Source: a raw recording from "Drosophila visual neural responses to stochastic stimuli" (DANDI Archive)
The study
The authors alter ion channel expression in single cell types of the fruit fly motion-detection circuit and ask how the timing of excitatory and inhibitory inputs relates to speed tuning. T4 (light edges) and T5 (dark edges) are direction-selective cells.

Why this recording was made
It is one of many from living flies, collected to compare T4/T5 responses between manipulated and control genotypes. By its label, this female is a genetic control carrying the slo (slowpoke potassium channel) overexpression transgene with no target cell type. T4 and T5 express GCaMP6f, brighter when calcium rises; two-photon imaging of the optic lobe, 930 nm excitation. Left: fluorescence. Right: dF/F against each pixel's 25th percentile in this clip, black -32.2% to white +380.2%, dim pixels damped. The session included sine-wave gratings, but what was shown during this clip, and when, is not stored. Raw frames 1-780 of 12762, four averaged per frame: 195 frames, 0 to 59.69 s, if the stated 13 Hz is right (the series header says 3 Hz). Scale unknown; the view may be rotated or mirrored. Frames seem already motion-corrected, so black margins, jumps and false edge changes are possible; horizontal stripes or uniform flicker are probably stray stimulus light. Lightly smoothed; bleaching uncorrected. The clip was not chosen for its content.
Question for this movie: does T4/T5 calcium fluorescence change during this minute, and if so where and when?

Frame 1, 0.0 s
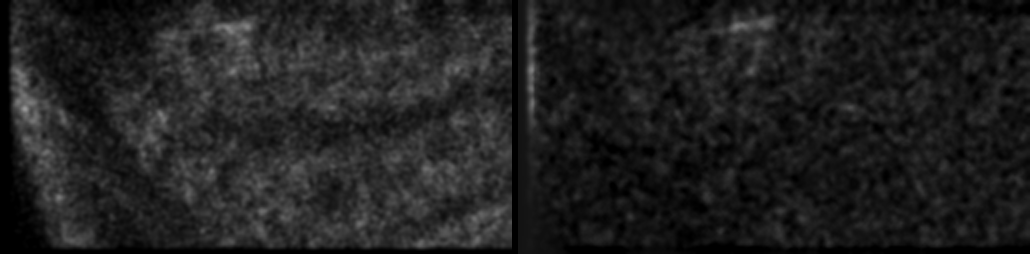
T4 and T5 neurons compute the direction of visual motion in the fly's optic lobe. From other work, T4 dendrites in medulla layer 10 pool excitatory and inhibitory inputs about moving light edges, T5 dendrites in lobula layer 1 do the same for dark edges, and both send axons to four lobula plate layers, one per preferred direction. Input timing helps set which speeds drive them best. Slowpoke, a calcium-activated potassium channel, could alter that timing by hastening repolarisation, but this control fly has no target cell type for the transgene, so its circuit should behave roughly as normal.

GCaMP6f fills broad, grainy bands of neuropil separated by darker lanes, with another labelled strip along one side; these are probably layered T4/T5 arbors, though the frame alone cannot assign them to lobula plate, lobula or medulla. Most arbors are near their low-calcium baseline, since dF/F is weak and speckled, including in the close-up. One small, elongated patch at the upper margin of the neuropil is above its own baseline, which may be local calcium activity in a few neurites or a slight shift of a bright structure. The thin line at the far edge is probably a registration artefact.

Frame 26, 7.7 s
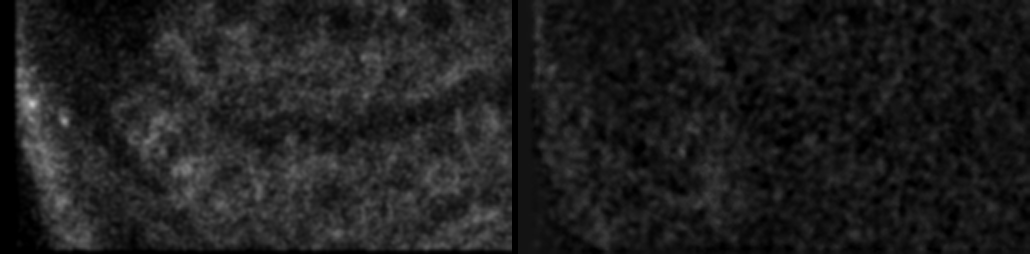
A subset of the T4/T5 arbors goes through a calcium rise, a plateau and a recovery. GCaMP6f brightens from 0.6 to 0.9 s at the band ends nearest the side strip, peaks near 2.8 s at about 80% dF/F in the lower band, holds near three-quarters of that until 4.6 s, then falls over the next three seconds until little remains at 7.7 s. The lower band responds most, the upper band and side strip only weakly, and arbors farther along the bands stay near baseline. That confinement argues against stray stimulus light.

T4/T5 arbors are retinotopic, so the active ends probably serve one part of visual space, with net excitation opening calcium channels there. GCaMP6f usually decays within about a second, so a plateau and a fall lasting several seconds suggest sustained and then weakening input, although stimulus timing is unknown. Arbors farther along keep their fine texture throughout, so a focus shift is unlikely to be the main cause.

The upper patch at 0 s has mostly gone by 0.3 s, while the edge line is brighter then and fades only over the next second or two. One misalignment therefore does not explain both, and a brief calcium signal in a few neurites remains possible.

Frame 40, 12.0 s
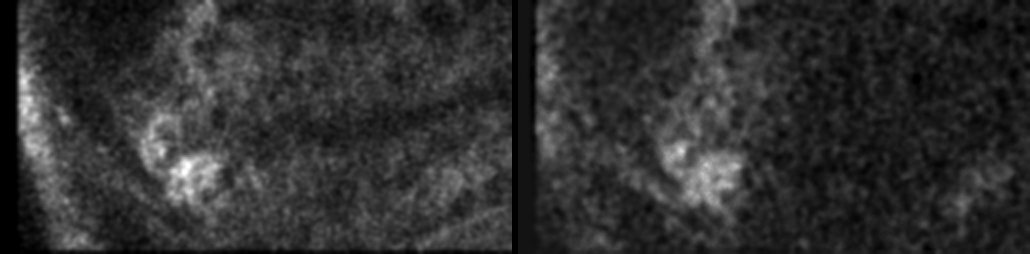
Small groups of T4/T5 arbors now become active one after another, before the band ends respond strongly again. GCaMP6f first rises in a thin oblique streak within the lower band at 8.3 s, then in a compact patch toward the band's far end from 8.9 s. By 9.8 s that patch is past its peak, though it stays weakly active until about 11.7 s, while the streak brightens and a third cluster lights at the lower margin. Such separate timing fits local inputs reaching a few neurites or terminals. Stray light cannot make such local patterns, although unlabelled, dark tissue also brightens slowly from about 9 s, probably because the screen is getting lighter.

The band ends rise weakly from 9.5 s, level off from 10.2 s, then jump between 11.4 and 12.0 s. The lower band again leads, but the active zone now extends up across the upper band, and part of the side strip brightens too. Activity spanning several bands probably reflects arbors serving one part of visual space. Its return to the region active near 2.5 s makes a focus shift less likely as the main cause, though whether a stimulus repeated is unknown.

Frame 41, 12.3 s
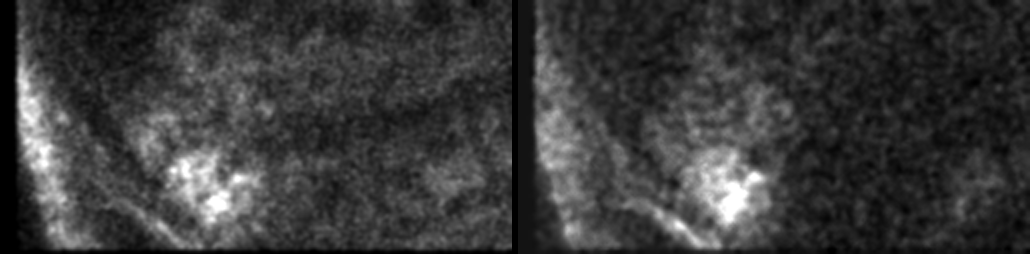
The T4/T5 response intensifies and its centre moves along the lower band, away from the side strip, within about 0.3 s. The arbors nearest the strip, among the brightest at 12.0 s, fall back, while those slightly farther along and toward the lower margin reach the highest dF/F so far. In the upper band the narrow active column fades, leaving a weaker, broader rise displaced the same way. In a retinotopic map, this could be excitation passing between neighbouring points in visual space, as when an edge moves, but the stimulus is unknown.

A thin process between the strip and the lower band also brightens, as does much of the strip itself. It may be a bundle of T4/T5 neurites carrying calcium signals. However, its sudden appearance alongside the rapid loss of the first arbors could equally mean the brain moved and a different plane came into view. Some of the apparent displacement may therefore be motion, on top of a real calcium rise.

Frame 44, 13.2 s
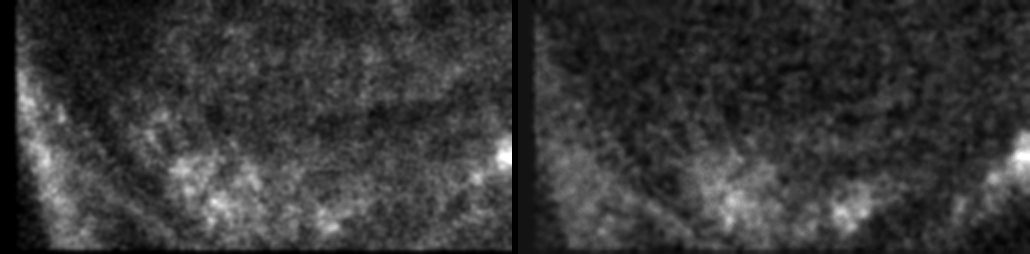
A front of calcium activity travels through the T4/T5 arbors of the lower band, away from the side strip. After the 12.3 s peak, GCaMP6f brightens in new clusters farther along at 12.6 s, then in others beyond them at 12.9 s, with the farthest still bright at 13.2 s. The arbors behind dim within a few hundred milliseconds but keep their grain in place, so this is neighbours firing in sequence; brain motion now looks less likely as the cause of the displacement than I suggested at 12.3 s.

At the band's far end, a second group rises from 12.6 s, also progressing away from the strip, and is strongest at the field edge by 13.2 s. Two fronts advancing the same way could reflect successive grating edges crossing a retinotopic map, though the stimulus is unknown.

The thin process and side strip peak near 12.6 s, then fade together, as expected if connected neurites share the calcium signal, though a brief focus shift remains possible. The upper band returns towards baseline.

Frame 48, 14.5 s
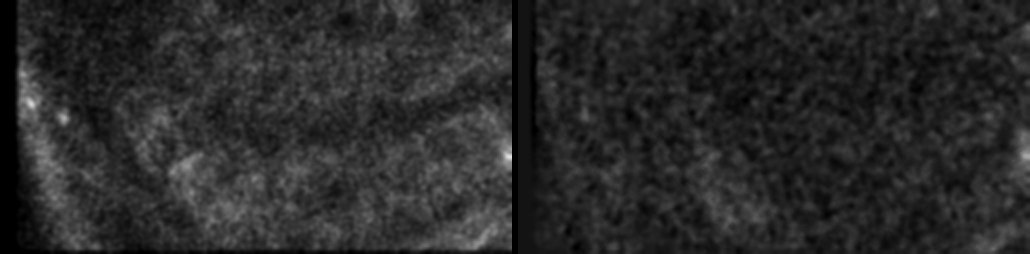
The T4/T5 response ends as the travelling front weakens and calcium recovers across the lower band. At 13.5 s the front still advances: the compact cluster bright at 13.2 s has dimmed, while arbors just beyond it, away from the side strip, are active. By 13.8 s only a weak patch farther along remains, and it is nearly gone by 14.5 s. Drive was probably passing to neighbouring arbors while losing strength, as if a moving edge had left or stopped.

Two groups instead fade in place. The arbors toward the side strip decline with a time constant of about 1 s, roughly as expected for calcium clearance and GCaMP6f decay without new excitation. The group at the field edge stays bright through 13.8 s, then falls to less than half by 14.5 s, so its input probably lasted longer. A thin streak at the lower margin near the field edge is just switching on at 14.5 s.

The strip and thin process lose most of their signal by 13.8 s, alongside the arbors. The punctum beside the strip stands out mainly because its surroundings dim, since its own contrast hardly changes, so a focus shift is not needed to explain the decay.

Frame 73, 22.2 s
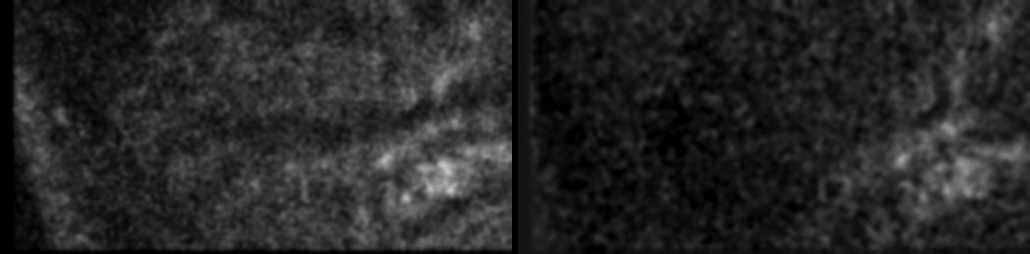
The T4/T5 arbors rest for several seconds, then a new calcium response begins at the far end of the bands, opposite the side strip. The last active groups, at the field edge and in a thin streak at the lower margin that peaks near 15 s, are close to baseline by 16.5 s, and no local response follows until 21.5 s. Such quiet suggests that these cells lacked effective drive, as expected if motion had stopped or lay outside their receptive fields. Arbors nearest the strip, with the strip itself, meanwhile sink slowly below their usual level while other arbors keep their texture, so resting calcium there probably falls. Background light stays about half as high again as before 9 s, so the screen was probably bright.

From 21.5 to 22.2 s, clusters in the lower band and a neighbouring streak brighten, with a weaker oblique trail through the upper band. The dark lane between them stays dim. Arbors near the strip, which led at 2.5 and 12.0 s, remain quiet, so a different retinotopic region is probably being excited. Activity in both bands may reflect T4/T5 subtypes sampling the same part of visual space. The groups fill in together within about 0.6 s without an ordered direction. Background light is falling by then, so a darkening scene may be the drive.

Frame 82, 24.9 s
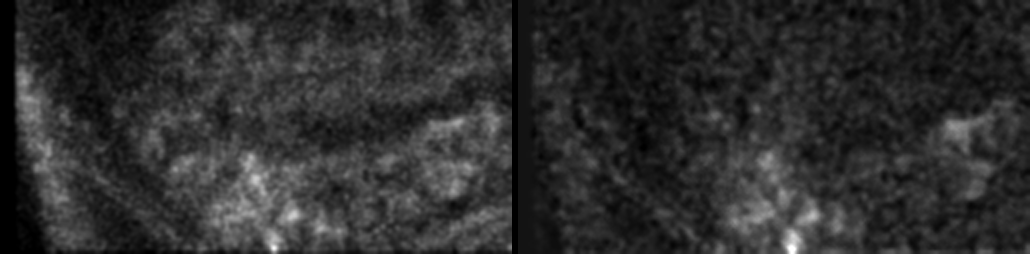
T4/T5 drive declines at the far end of the bands while a separate group of arbors nearer the side strip switches on. The far-end group stays active for over two seconds. Its oblique trail in the upper band is lost by 23.1 s, and by 24.9 s mainly a patch along the lower band's upper edge remains. Arbors within it brighten and dim at different times, so input probably persisted while shifting among neighbours.

A new front meanwhile starts beside the strip. The arbors nearest it stir weakly at 24.0 s, an oblique group just beyond them follows at 24.3 s, and a compact cluster farther along the lower band is bright at 24.6 s. By 24.9 s it has dimmed, while arbors beyond it, away from the strip, and a focus at the lower margin light up. This repeats the direction and roughly the pace of the 12.3 to 13.2 s front, supporting ordered excitation across a retinotopic map. The strip and oblique neurites beside it also become clearer in raw fluorescence with little dF/F, so a slight focus shift may contribute.

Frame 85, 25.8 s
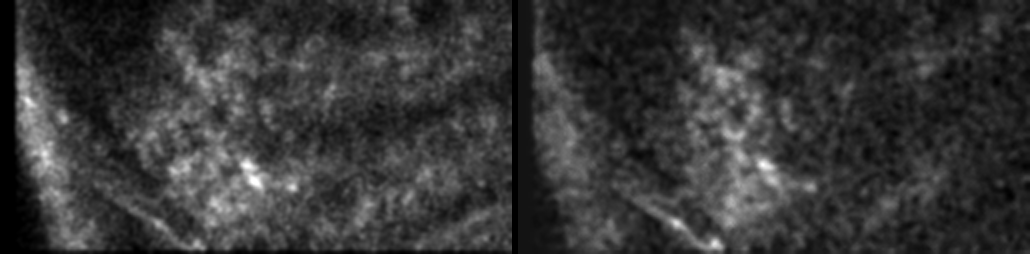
A second T4/T5 response builds at the band ends nearest the side strip while the first front runs out along the lower band. The bright focus at the lower margin at 24.9 s gives way to one farther from the strip at 25.2 s and a weaker one beyond it at 25.5 s, with little left by 25.8 s. This strengthens the case for ordered excitation moving away from the strip. The far-end group fades by 25.5 s.

Behind the front, a column of arbors spanning both bands rises from 25.2 to 25.8 s, and one cluster in it brightens nearly in place. This is roughly the region active at 12.0 s, so drive has probably returned to the same part of visual space, perhaps with a new edge. The strip and thin process rise with it, as at 12.3 s, which fits calcium in connected neurites. However, a thin line at the tissue edge and a sharper punctum beside the strip suggest that slight brain movement adds to their gain.

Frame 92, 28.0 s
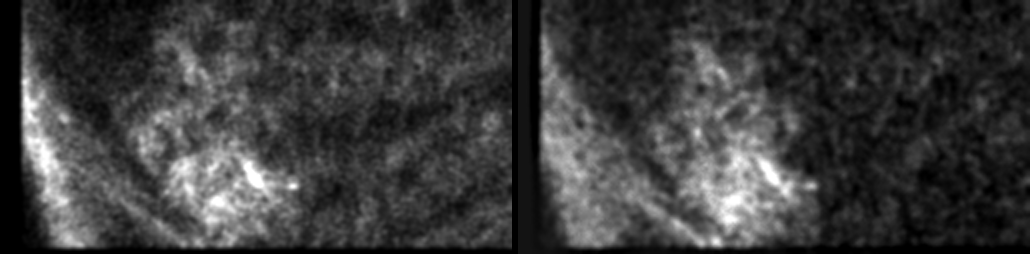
T4/T5 arbors at the band ends nearest the side strip stay active and strengthen, but this time no front leaves them. The bright cluster seen at 25.8 s holds its place throughout, and new clusters at the lower margin switch on at 27.1 s. By 28.0 s the arbors between them have filled in, while the active zone still stops just beyond the first cluster. Unlike the 12.3 to 13.2 s front, this looks like sustained or repeated drive to one retinotopic region, with calcium probably entering faster than it is cleared. Persistent grating motion could do this, but the stimulus is unknown.

The upper band shares the response more weakly. Beyond the active zone, a small group in the lower band at 27.1 s and another at the field edge at 27.4 to 27.7 s rise only briefly.

The thin process dims by 26.5 s, then recovers with a broad gain in the strip from 27.1 s. Shared calcium signals are possible, but the shifting tissue edge suggests that movement contributes there.

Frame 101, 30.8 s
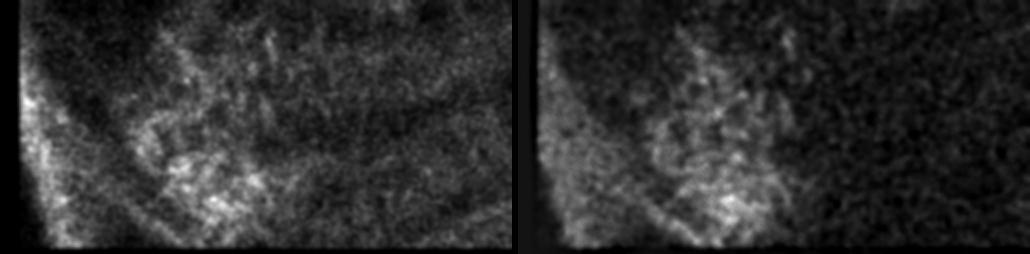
The T4/T5 response beside the side strip outlasts its peak and declines gradually, without a front leaving it. GCaMP6f falls most between 28.0 and 28.9 s, then more slowly, yet both bands remain above baseline at 30.8 s. Calcium left behind by a single brief input should clear faster, so weakening drive probably continues, perhaps with adaptation. The active zone keeps nearly the same outer limit while arbors beyond it stay quiet, consistent with drive confined to one retinotopic region.

Arbors within it differ: the elongated cluster at its outer edge dims by 28.9 s, partly recovers by 29.5 s, is clear again at 30.2 s and is nearly lost at 30.8 s, while the lower-margin clusters persist. Its input may fluctuate, but a punctum beside the strip sharpens as the cluster first dims, so focus shifts probably contribute.

The strip and thin process weaken alongside the bands but stay elevated. Connected neurites could share this calcium signal, although a sustained tissue displacement slowly reversing could also explain part of it.

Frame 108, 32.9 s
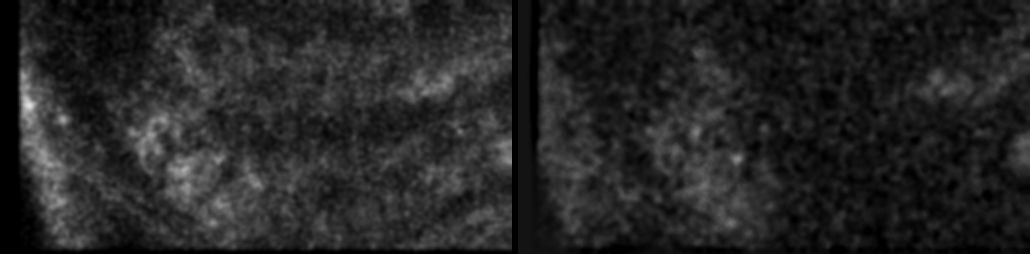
The T4/T5 arbors beside the side strip lose most of their long calcium response, and as it fades, drive appears at the opposite end of the bands. GCaMP6f falls in both bands, mostly between 31.4 and 32.6 s, to about a quarter of its 28.0 s level at 32.9 s. The active zone dims largely in place, with no front leaving it, and more slowly than the indicator alone would, so input probably weakened across one retinotopic region while calcium was pumped out. The outer-edge cluster, which fell at 30.8 s, holds its level until 32.0 s while its neighbours fade, so it stands out again before fading too.

The thin process is prominent at 31.1 s, then declines with the strip. This fits shared calcium in connected neurites, although the punctum beside the strip stays sharper, so a focus shift may contribute.

At 32.9 s, an elongated group in the upper band and a compact one at the field edge switch on together, absent at 32.6 s. The arbors between them and the fading zone stay quiet, so this looks like new excitation elsewhere in visual space, not spread from the old response; one frame cannot show its direction.

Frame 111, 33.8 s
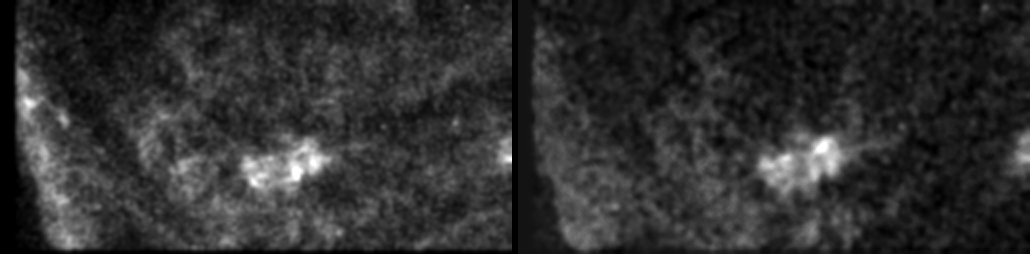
A front of T4/T5 activity now sweeps the other way, toward the side strip. At 33.2 s the upper-band group concentrates into a compact bright cluster, while a small group at the lower margin switches on. By 33.5 s the upper cluster has largely faded, and a thin streak and a lower-band patch nearer the strip are active. At 33.8 s that patch and arbors just beyond it reach one of the strongest responses so far, and lower-margin activity has shifted the same way. Neighbours firing in sequence in fixed tissue would fit an edge crossing the retinotopic map opposite to the 12.3 to 13.2 s front, though the stimulus is unknown.

The two fronts take different routes. This one runs mainly along the side of the lower band that faces the dark lane, whereas the 12.3 to 13.2 s front ran along its lower margin. The band may therefore hold adjacent layers tuned to opposite directions, as in the lobula plate, where T4/T5 axons of each preferred direction end in their own layer (PMC5582866). A thin neurite trailing from the bright cluster probably shares its calcium.

The field-edge group stays active throughout, suggesting separate, lasting input.

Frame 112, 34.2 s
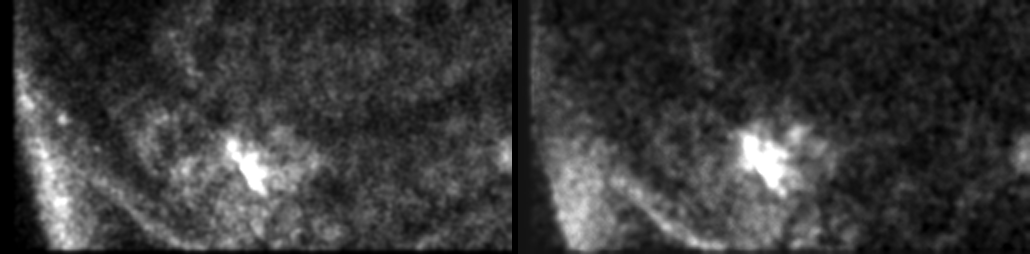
The front heading toward the side strip gathers into one intense T4/T5 group. The strip-facing half of the patch seen at 33.8 s becomes an oblique cluster that saturates the dF/F display, extending slightly nearer the strip. The arbors behind it, brightest at 33.8 s, drop to modest levels, and the field-edge group weakens. Drive has probably passed to the neighbouring retinotopic position, where many arbors now take up calcium together. This supports the reversed direction, though the step is short.

The side strip and thin process brighten abruptly, with a weaker, diffuse rise at the lower margin. The process brightens along its length within one 0.3 s step, as at 12.3 s, again when activity lies in this part of the lower band. That recurrence fits neurites sharing the active cells' calcium. Yet such sudden appearance, with the rapid dimming behind the front, also suits a brief plane shift, which could exaggerate both changes; the much stronger cluster itself is harder to explain that way.

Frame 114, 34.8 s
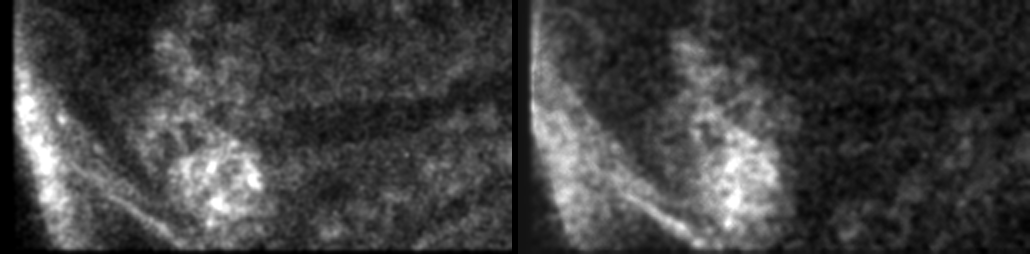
The front reaches the arbors near the side strip and broadens, as a few strongly driven T4/T5 neurites give way to many moderately active ones. The intense oblique cluster persists at 34.5 s while arbors on its strip-facing side and below it fill in. By 34.8 s only its lower tip stays bright, amid several smaller clusters in the lower band, and a weaker oblique trail has risen through the upper band. Arbors behind the front fall to baseline, and the field-edge group is nearly off by 34.5 s. Drive has probably moved on to the retinotopic region active at 12.0 and 28.0 s, this time entered from the opposite side, with both bands again sharing it.

The strip and thin process stay elevated, so the shift I called brief at 34.2 s would have to be sustained. Shared calcium remains possible, but a stronger tissue-edge line and sharper oblique neurites suggest that movement contributes, perhaps also to the cluster's rapid change in shape.

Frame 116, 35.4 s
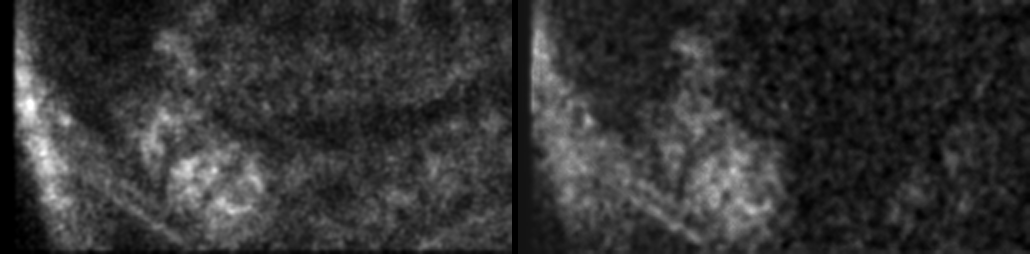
The T4/T5 response near the side strip passes its peak, and the front that arrived from the far end stops here. GCaMP6f falls in two steps across the lower-band group, fastest in the small clusters that were brightest at 34.8 s, leaving a moderate, more even signal by 35.4 s. The group keeps its outer limit as it dims, so drive is probably weakening across one retinotopic region while calcium is cleared. One curved cluster toward the lower margin still stands out, suggesting that its input lasts longer.

In the upper band, two compact spots along the oblique trail flare at 35.1 s and largely fade by 35.4 s, probably brief local inputs. A weak group farther along the lower band behaves similarly.

The strip and thin process decline with the bands, as expected if connected neurites share the calcium. However, a loop of neurites between strip and lower band becomes clearer in raw fluorescence with only modest dF/F, so a slight focus shift probably contributes.

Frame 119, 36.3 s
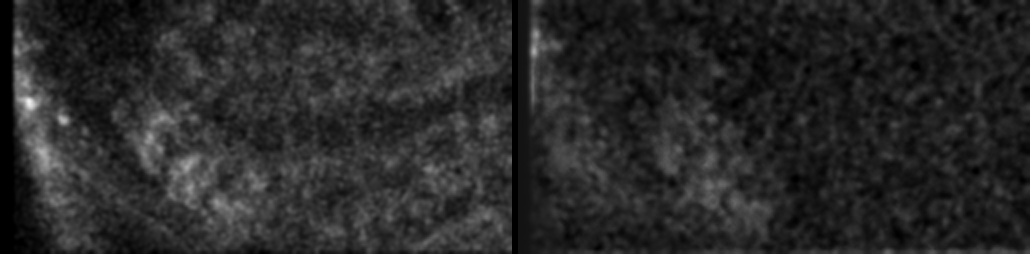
The T4/T5 arbors near the side strip return most of the way to baseline, as though excitation has stopped rather than merely weakened. GCaMP6f dims across both bands in steps over 0.9 s, leaving a remnant in the lower band at 36.3 s that is about a quarter of its 34.8 s level. The group fades largely in place, with no front leaving it. Its time constant of about 1.1 s is much quicker than the lingering decline after 28.0 s and close to the indicator's usual decay, so calcium is probably being cleared with little new entry.

The curved cluster near the lower margin has already lost its prominence by 35.7 s, so the longer input I suggested for it was at most brief. The weak group farther along the lower band is also gone by then.

The thin process fades with the arbors but somewhat faster, with a time constant of about 0.8 s, dropping most between 35.4 and 35.7 s. A fine neurite can clear calcium faster, so this fits a calcium signal shared with the arbors. The tissue edge does not shift at this step, so movement within the plane is not the cause.

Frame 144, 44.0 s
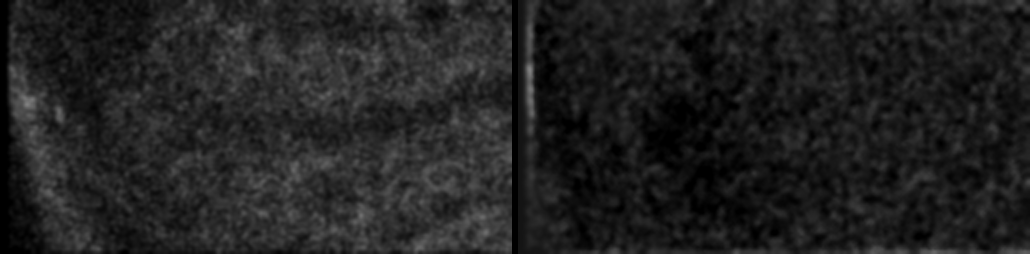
T4/T5 arbors give one more brief local response, then rest for over five seconds. A compact cluster in the lower band, well away from the side strip, switches on at 36.6 s, peaks at 36.9 to 37.2 s and is nearly off by 38.2 s, staying in place throughout. Fainter neighbours and a lower-margin group accompany it, and a separate group at the field edge of the upper band peaks slightly later, at 37.5 s. Input was probably short and local, with no clear front, and calcium cleared at about GCaMP6f's usual rate.

The remnant near the strip is almost gone by 37.5 s, supporting the end of excitation there. The quiet from 38.8 s resembles that from 16.5 to 21.5 s, and background light is raised in both, as if effective motion were absent in front of a bright screen.

From about 41 s the arbors near the strip fall slightly below baseline, while their loops and the strip's puncta lose definition, much as in the earlier rest. Arbors farther along keep their texture, and the earlier dimming reversed, so bleaching or whole-field focus drift is unlikely. Resting calcium near the strip is probably lower, though a local plane shift remains possible.

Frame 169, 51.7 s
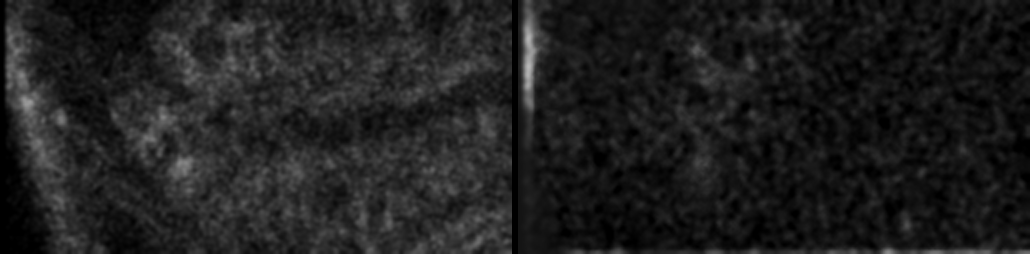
T4/T5 arbors leave their rest as a second front sweeps toward the side strip. After a faint rise in the upper band's far end at 45.2 s, arbors on both sides of the dark lane light up at 45.5 s. By 45.8 s activity concentrates in the lower band, then moves through its middle at 46.2 and 46.5 s, reaches oblique neurites near the strip at 46.8 s and fades there by 47.4 s, with brief spots in the upper band. Neighbours fire in turn over about two-fifths of the field in 1.3 s, at about the pace of the 33.2 to 34.5 s front and along the same lane-facing side of the lower band. An edge crossing the map in the same direction would explain that. Background light now falls, whereas it rose around 33 s; if a dark edge replaced a light one, T5 may carry this front and T4 the earlier one, but that is a guess.

At 48.9 to 49.2 s two thin neurites at the lower margin and an oblique trail through the upper band are active. The neurite nearer the strip fades as the farther one peaks at 49.5 s, leaving a weak remnant until about 51.1 s, as if weak drive passed away from the strip.

Arbors near the strip regain their resting signal abruptly as the front arrives, at 47.1 s, so returning calcium explains their earlier dimming better than slow focus drift.

